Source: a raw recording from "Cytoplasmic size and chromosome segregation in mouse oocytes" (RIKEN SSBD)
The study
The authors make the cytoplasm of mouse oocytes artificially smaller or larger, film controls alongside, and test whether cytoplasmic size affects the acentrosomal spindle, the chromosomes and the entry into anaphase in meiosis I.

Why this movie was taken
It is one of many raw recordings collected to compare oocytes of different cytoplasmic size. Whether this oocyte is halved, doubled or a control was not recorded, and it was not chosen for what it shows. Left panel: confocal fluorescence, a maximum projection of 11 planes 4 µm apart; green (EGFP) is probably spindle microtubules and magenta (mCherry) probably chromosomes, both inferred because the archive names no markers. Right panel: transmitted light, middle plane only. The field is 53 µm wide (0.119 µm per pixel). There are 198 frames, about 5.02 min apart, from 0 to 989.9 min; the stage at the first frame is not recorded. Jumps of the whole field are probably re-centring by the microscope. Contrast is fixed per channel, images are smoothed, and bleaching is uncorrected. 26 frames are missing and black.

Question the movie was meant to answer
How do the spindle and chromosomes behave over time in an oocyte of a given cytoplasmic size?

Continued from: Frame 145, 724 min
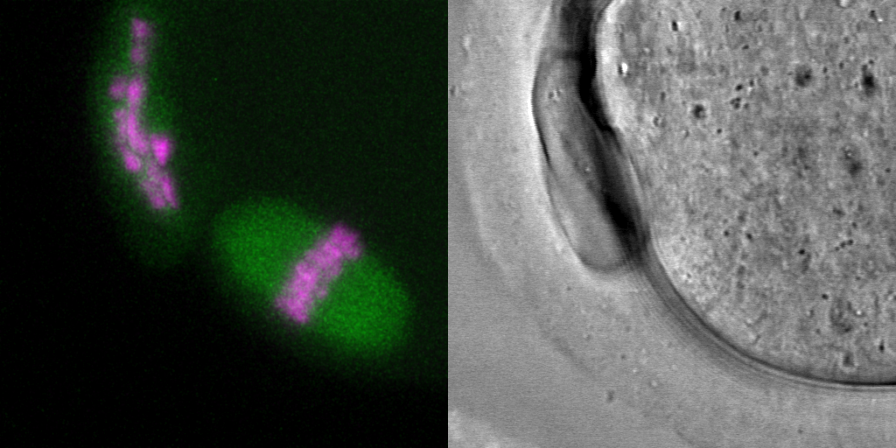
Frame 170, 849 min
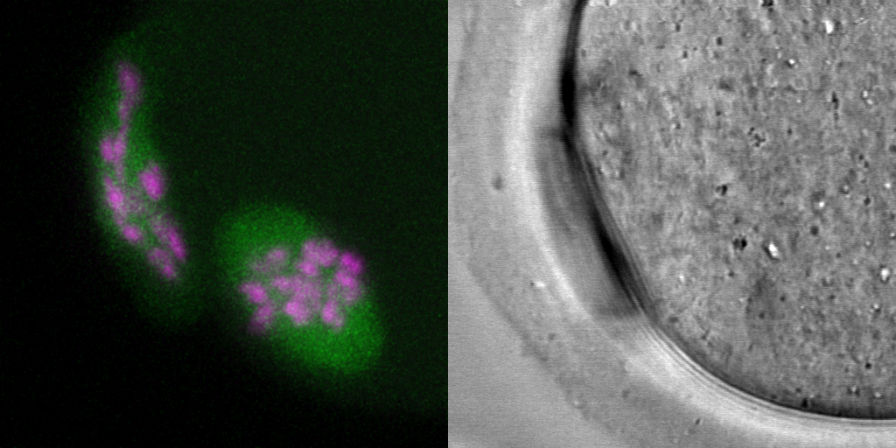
The oocyte keeps an intact metaphase II spindle without separating sister chromatids, but the spindle probably swings nearly end-on and partly back. The tight plate opens by 744 min; from 764 to 809 min, roughly 20 spaced dyads fill a disc about 16 µm across, while the microtubule array shortens in projection to nearly the same width. By 829 min the elongated barrel has returned, and at 849 min it is about 25 µm long again, with its plate still oblique. Disassembly and rebuilding would explain this coordinated recovery less well.

The polar body's chromosome row largely keeps its order, so the spindle probably pivoted beneath the cortex, perhaps driven by actomyosin flow; the oocyte could also have turned independently of its polar body. About 275 min without anaphase since the first plate strengthens the case for Emi2-dependent arrest.

The polar body's chromosomes become more beaded and lie scattered through a spindle-shaped microtubule array about 23 µm long and 8 µm wide, nearly as bright as the oocyte's spindle. They line its sides and tapering ends rather than its equator, so microtubules persist there without chromosome alignment.

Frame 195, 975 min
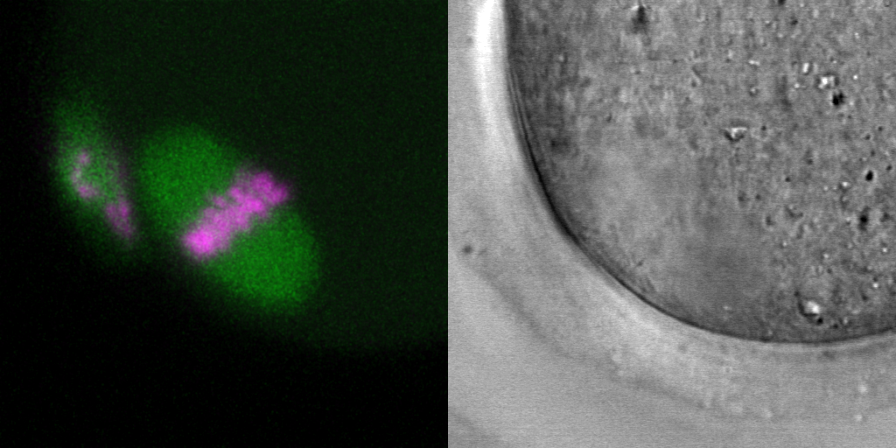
The oocyte remains in what is now convincingly metaphase II arrest: about 400 min after its first plate, its sister chromatids are still together. The plate, spread obliquely at 849 min, narrows through 889 min, opens again at about 899 min, and then closes to a bar about 4 µm thick at 955 min, staying nearly as compact at 975 min. The barrel, about 25 µm long, lies along the cortex and shortens slightly only when the plate opens. This completes the return from the end-on swing, so tilting again explains the changes better than lost alignment. Without sperm-triggered calcium signals, Emi2 probably keeps APC/C inhibited and Cdk1 active, while microtubules turn over within a spindle of steady length.

The polar body's visible chromosome row shrinks from about 26 to 11 µm, beginning with an abrupt loss between 889 and 899 min as the plate opens. It has probably moved partly outside the imaged depth rather than lost chromatin: its lens and the oocyte's indentation disappear from the transmitted-light plane as the spindle's granule-poor zone enters it. The shared timing favours a roll of the whole oocyte, though refocusing could contribute. The remaining chromosomes lie in an array as bright as the oocyte's spindle, and still form no plate.

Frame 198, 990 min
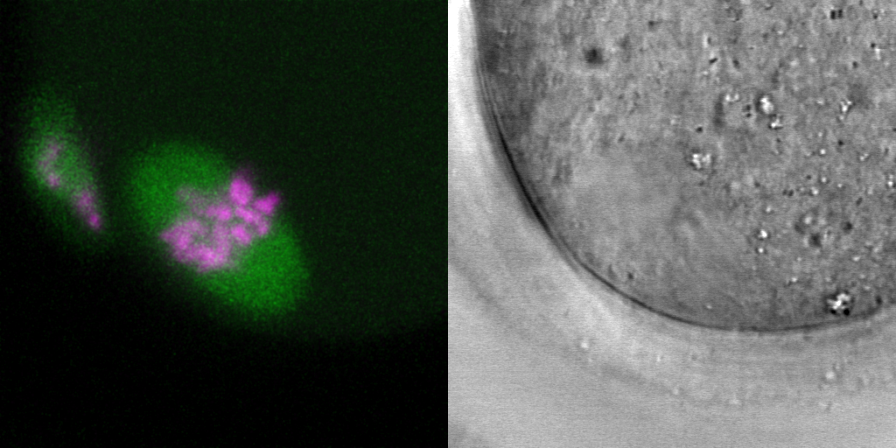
The oocyte still shows no anaphase II as the recording ends, although its metaphase plate opens once more. The bar, about 5 µm thick at 975 min, becomes a field of distinct clumps about 10 µm deep along the spindle by 985 min and stays similarly open at 990 min. Separating sister chromatids should form two opposing sets with a gap between them, but these dyads stay mixed around the equator.

The barrel remains about 25 µm long and parallel to the cortex. A tilt of roughly 25–30 degrees would expose the plate this much while hardly shortening so broad a spindle. Because the polar body's chromosome row keeps its shape, the spindle probably pivots on its own, perhaps moved by cortical actomyosin. Real loosening or the very start of anaphase cannot be excluded without later frames, but the earlier reversals favour tilting within an Emi2-dependent arrest. The oocyte's treatment remains unknown; even with a volume that looks near normal, this sequence alone cannot show an effect of cytoplasmic size.

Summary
A mouse oocyte keeps its homologues paired until Cdk1 activity drives meiosis. It then builds a spindle without centrosomes and divides very unequally, keeping most of its cytoplasm. Here the germinal vesicle breaks down between 5 and 10 min and the chromatin condenses. Microtubules, presumably nucleated around chromatin, form a round mass ringed by bivalents at 60–70 min and elongate to nearly 30 µm by 146 min. By 211 min this is a bipolar barrel; it shortens from about 34 µm (186 min) to 28 µm as the bivalents nearly align by 271 min. Homologues separate between 367 and 377 min, as expected when APC/C activates separase. The polar body forms by 437 min, and the central spindle fades by 472 min, although abscission is not resolved. The oocyte re-enters meiosis II without a visible nucleus: about 20 compact bodies, presumably dyads, surround a microtubule mass by 492–533 min, and a bipolar spindle stands by 573 min. No anaphase II follows through 990 min, which fits metaphase II arrest, probably maintained by Emi2. The polar body keeps a microtubule array about as bright as the oocyte's spindle, but its chromosomes never form a plate.

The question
The movie answers the descriptive question partly. The 60–271 min frames show the spindle growing, elongating and then compacting as the bivalents congress, with anaphase I about 360–370 min after germinal vesicle breakdown. The 377–472 min frames show segregation and polar body formation, and those from 573 min a lasting meiosis II spindle. The spindle is tilted from about 332 min, so alignment just before anaphase cannot be judged; projection also hides exact chromosome counts, kinetochore attachments and whether segregation was equal, and checkpoint activity was not measured. The effect of cytoplasmic size is not answered. The cortex fits a cell roughly 70 µm across, probably of near-normal volume, but its treatment is unrecorded. In three other recordings from the set, one of them of an oocyte only about 55 µm across, anaphase comes later, roughly 430–470 min after breakdown. This oocyte is thus the fastest of the four, but so few cells of unknown treatment cannot tie timing or spindle length to volume.

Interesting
First, the meiosis II plate repeatedly opens and closes (613–648, 648–724, 724–955 and 975–990 min). The projected spindle tends to shorten when the plate opens, and is nearly end-on around 764–809 min, which makes spindle pivoting or oocyte rolling likely, with moderate to high confidence; occasional loss of alignment remains possible. Three-dimensional pole and kinetochore tracking, with and without Arp2/3 or myosin inhibition, would separate these.

Second, the polar body retains dense microtubules from 472 min to the end, yet its chromosomes stay strung along them while the oocyte's form a plate. The array is clear; why alignment fails is a guess, perhaps the flattened shape, unfocused poles or low Cdk1 activity. The other three recordings also show microtubule arrays with unaligned chromosomes in polar bodies. Pole and kinetochore markers with a Cdk1 sensor could test this.

Third, the chromosome set entering the polar body is pulled into two clumps joined by a thin trail at 412–417 min, reunites by 427–437 min and still trails a small body at 442–452 min. In the other three recordings the sets separate as compact plates, although one has a single lagging body. Stretching by the furrow or late-corrected lagging chromosomes could explain it; overlap keeps confidence low. Kinetochore tracking through anaphase I and chromosome counts in spread meiosis II oocytes would test for missegregation.

